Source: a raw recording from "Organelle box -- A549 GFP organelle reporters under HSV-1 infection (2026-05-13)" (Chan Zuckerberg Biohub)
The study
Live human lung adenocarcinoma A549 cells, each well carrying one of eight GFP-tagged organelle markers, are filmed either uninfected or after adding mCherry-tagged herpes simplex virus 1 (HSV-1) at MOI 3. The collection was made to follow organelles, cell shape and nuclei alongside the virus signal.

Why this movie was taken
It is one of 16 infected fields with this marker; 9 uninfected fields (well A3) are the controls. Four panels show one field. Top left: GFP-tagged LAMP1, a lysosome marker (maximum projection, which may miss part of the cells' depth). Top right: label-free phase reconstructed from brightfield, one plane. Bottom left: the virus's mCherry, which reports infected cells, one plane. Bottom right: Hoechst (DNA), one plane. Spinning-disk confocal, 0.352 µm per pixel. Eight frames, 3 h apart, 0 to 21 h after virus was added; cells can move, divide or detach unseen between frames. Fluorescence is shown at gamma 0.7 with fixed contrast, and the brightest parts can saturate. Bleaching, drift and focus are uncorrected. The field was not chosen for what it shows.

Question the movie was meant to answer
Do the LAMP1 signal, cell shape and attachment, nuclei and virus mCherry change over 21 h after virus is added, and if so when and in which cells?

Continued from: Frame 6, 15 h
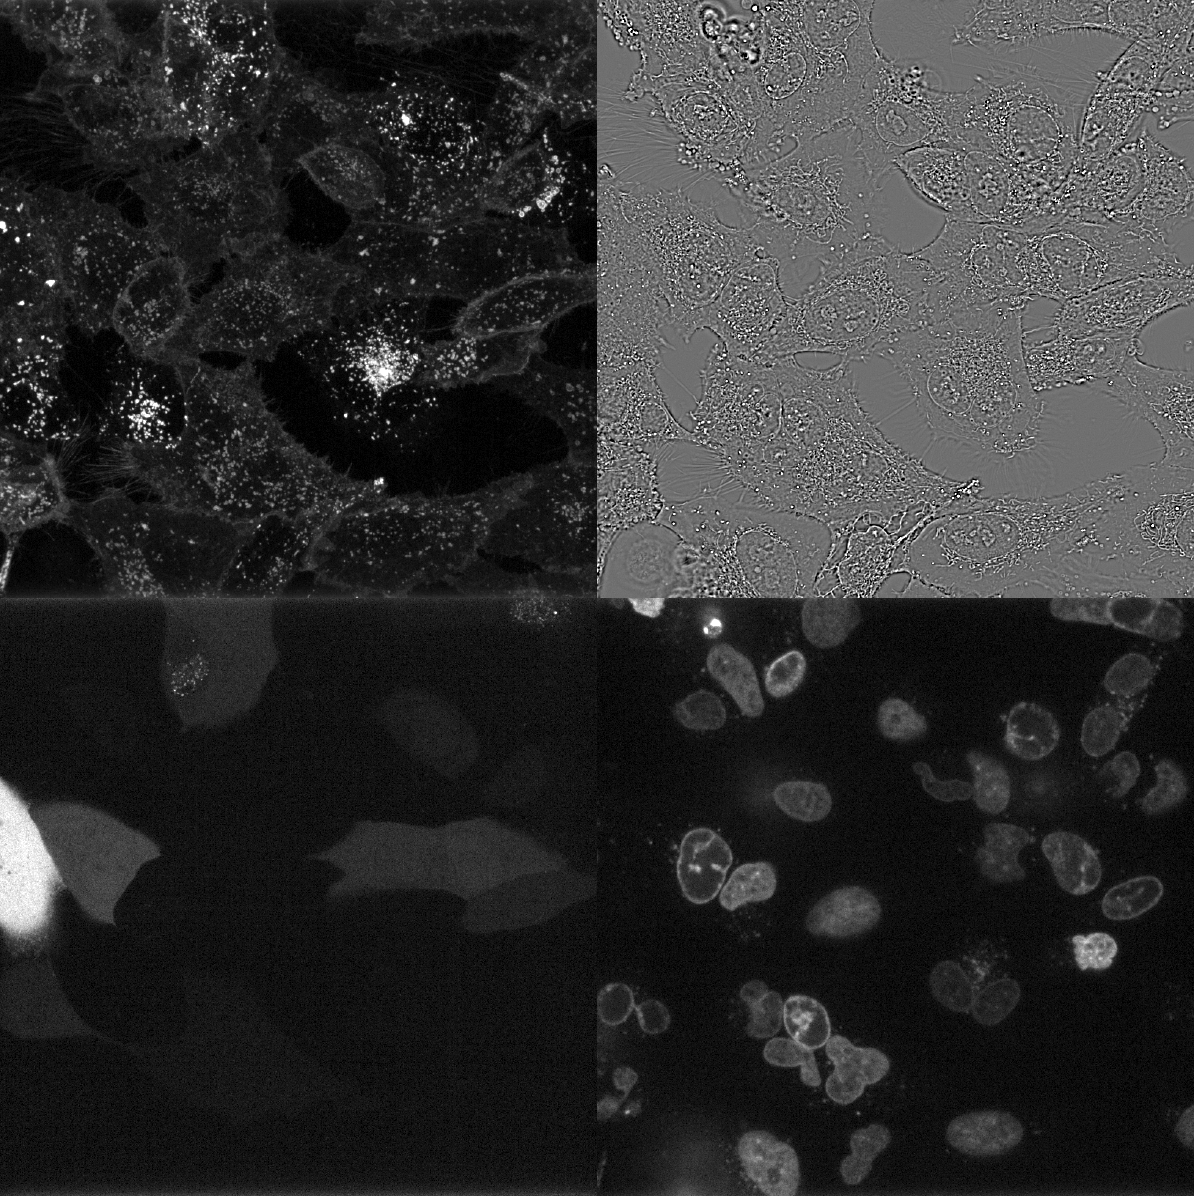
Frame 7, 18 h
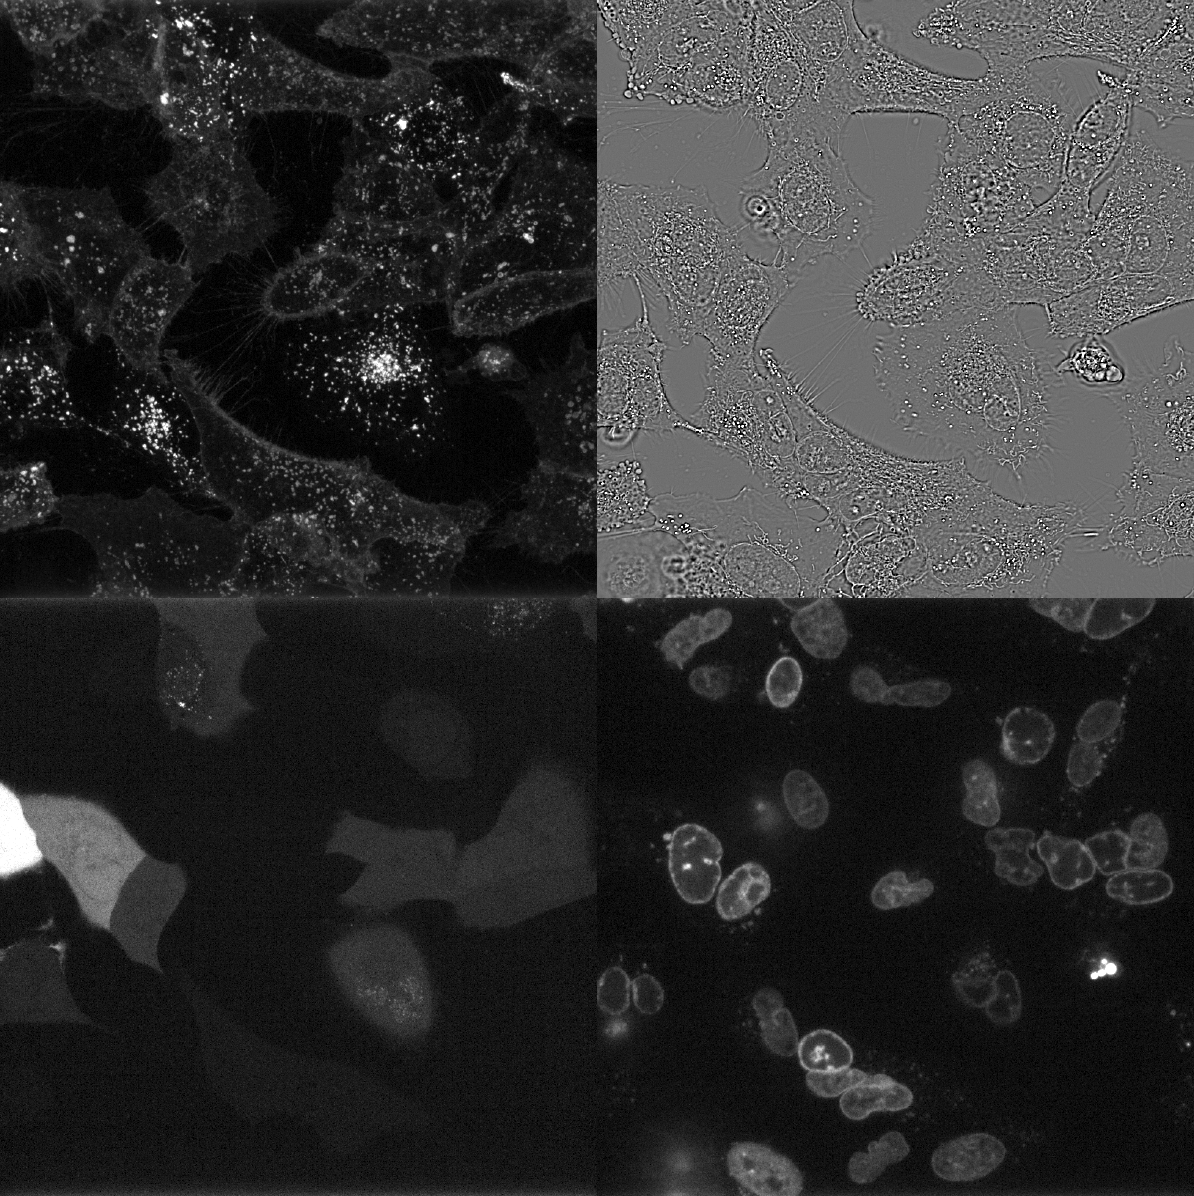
Infection now includes the bright-LAMP1 binucleate cell, which was reporter-negative at 15 h. It has diffuse virus mCherry plus puncta over its rimmed nuclei, yet keeps its perinuclear lysosome cluster, so reporter onset does not immediately disperse lysosomes. The puncta avoid LAMP1, so they are more likely nuclear viral assemblies than lysosomes.

At the left, the first bright cell is leaving: its body has shrunk toward the edge, with bright mCherry remnants on a neighbour's border. The infected cell beside it brightens about threefold and its LAMP1 starts to gather into fewer, larger bodies, one interval after its reporter appeared. The compact cell beyond turns positive as its nucleus changes from textured to rimmed and stranded, still with dispersed puncta. This outward order strengthens the case for cell-to-cell spread, although staggered starts still fit.

The right-hand group gains a large positive body spanning several abutting nuclei, one probably of the right-edge cell that earlier had swollen lysosomes without reporter. Its even mCherry matches its neighbour's level, as cell fusion would produce, but overlap or similar output would also fit. Reporter in the upper cell rises little, so output differs strongly. In the top compact cell, some puncta now lie beyond the nuclear rim, perhaps viral particles or protein leaving the nucleus.

Below this group, a reporter-negative cell with a lobed nucleus collapses into refractile blebs, with very condensed DNA and compacted LAMP1. It probably died by apoptosis, from undetected infection or independently. Gaps merge to about 11% of the field, but most cells remain attached.

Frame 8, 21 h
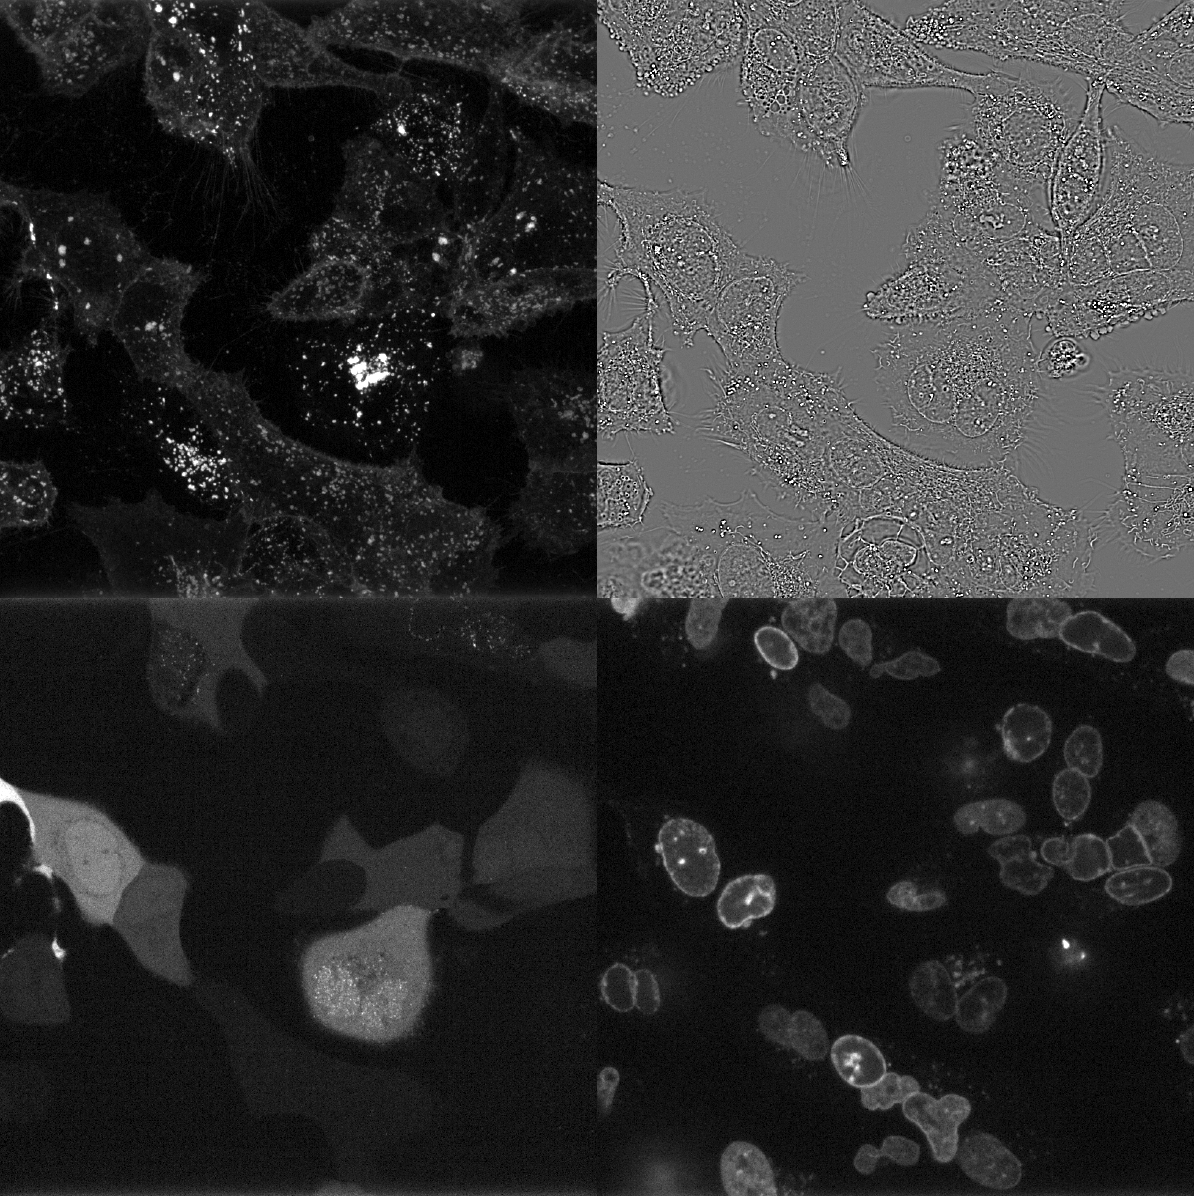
Late infection now transforms the binucleate cell. Its virus mCherry rises more than threefold within 3 h, and many puncta fill both nuclear areas while sparing the LAMP1 cluster between them, as nuclear viral assemblies would. Its perinuclear lysosomes, intact at reporter onset, merge or pack into a few very bright bodies, still accompanied by Hoechst specks.

The left-edge cell's neighbour has stopped brightening, with mCherry slightly higher in its nucleus than its cytoplasm. Its LAMP1 is now reduced mostly to a few large bodies, and the compact cell beyond it, reporter-positive since 18 h and still brightening, has gathered its puncta into one large cluster. Coarsening has therefore followed reporter outward from cell to cell, within 3 to 6 h. The left-edge cell itself has withdrawn further, to bright strands; its body may have retracted out of view or detached.

The upper and right-hand positive cells remain dim, so output stays uneven. A cleft now separates the two main right-hand bodies, while abutting nuclei remain together in the outer one. A reporter-negative cell above the large gap pulls upward, leaving retraction fibres, so retraction still exceeds detectable infection; cell-free area reaches about 16% of the field. The apoptotic cell persists as a smaller blebbed remnant with less in-plane condensed DNA.

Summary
HSV-1 takes over the nucleus, replicates its DNA there and remodels the cell while viral proteins accumulate. In this A549 sheet, that programme unfolded asynchronously. From 0 to 6 h no cell showed virus mCherry, although a small gap had opened by 6 h and one nucleus probably already held voids. At 9 h three cells became faintly positive, with DNA pushed toward nuclear rims, probably by growing replication compartments. By 12 h the left-edge cell had brightened about tenfold, narrowed and coarsened its LAMP1 lysosomes. Its neighbours and several other cells turned positive from 12 to 18 h, and LAMP1 coarsened next to it by 18 h and one cell further out by 21 h. The bright-LAMP1 binucleate cell turned positive at 18 h; by 21 h it had brightened sharply, with puncta filling its nuclear areas and its lysosomes packed into a few large bodies. The left-edge cell was withdrawing by 18 h and reduced to bright strands at 21 h. Other positive cells stayed dim, and many showed no clear reporter. Gaps grew from almost none to about 16% of the field, and apoptotic cells included reporter-negative ones.

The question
Largely answered for virus and nuclei, partly for the rest. Virus mCherry clearly rises in individual cells from 9 h, and rimmed, emptied nuclei accompany it, as known for HSV-1 replication compartments (PMC6832731); three uninfected fields showed no mCherry-positive cell bodies and only an occasional rimmed nucleus. LAMP1 becomes fewer, larger bodies after reporter in the left-edge cell (12 h), its neighbour (18 to 21 h), the next cell and the binucleate cell (21 h). Across three infected fields mean LAMP1 spot size rose slightly, whereas it fell in three uninfected ones, which supports a link; yet puncta persist in other positive cells. LAMP1 haze within cells fell about 60% here but also 22 to 37% in uninfected fields, so part is bleaching or culture change. Retraction involves reporter-negative cells, but cell-free area shrank in all three uninfected fields (35 to 14%, 38 to 11%, 19 to 1%) while it grew here, and grew after 6 h in two other infected fields. Gap opening therefore goes with the infected well, though with one well per condition and sparser control fields the virus is a likely cause, not a proven one. Three-hour gaps, single planes and focus changes limit tracking.

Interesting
1. Reporter appears outward from the left-edge cell (12, 15, 18 h), and many cells remain negative despite MOI 3. In fibroblasts given a nominal MOI of 2, about half became reporter-positive and later waves at 8 and 11 h were attributed to secondary infection (PMC6570482), so a lower effective dose plus cell-to-cell spread is plausible. Moderate confidence in the order, low in the cause. Add neutralising antibody after entry, or a glycoprotein E mutant, and track first reporter against contact.

2. Nuclear remodelling and reporter brightness are poorly matched: the upper cell probably had voids at 6 h, before detectable mCherry, then stayed dim with a rimmed nucleus. Nuclear texture may reveal infection earlier, or some infections may stall. Moderate confidence. Stain for ICP4 and ICP8 at several times, and test whether blocking viral DNA synthesis prevents the voids.

3. Some infected cells gather mCherry puncta over nuclei and away from LAMP1, whereas the brightest left-edge cells look mainly diffuse. The puncta could be capsid or viral protein assemblies, or reporter aggregates; some tagged VP26 capsid proteins aggregate in nuclei (PMC3432071). Fairly sure of the pattern, unsure of its identity. Confirm which protein carries mCherry, then use capsid staining and correlative electron microscopy.

4. In the right-hand group several nuclei abut within bodies of almost equal mCherry, one of them probably including a cell that had swollen lysosomes hours before reporter. Fusion is possible, though HSV-1 syncytia are usually linked to particular viral mutations (PMC5962101). Low confidence. Use a membrane label and shorter intervals.

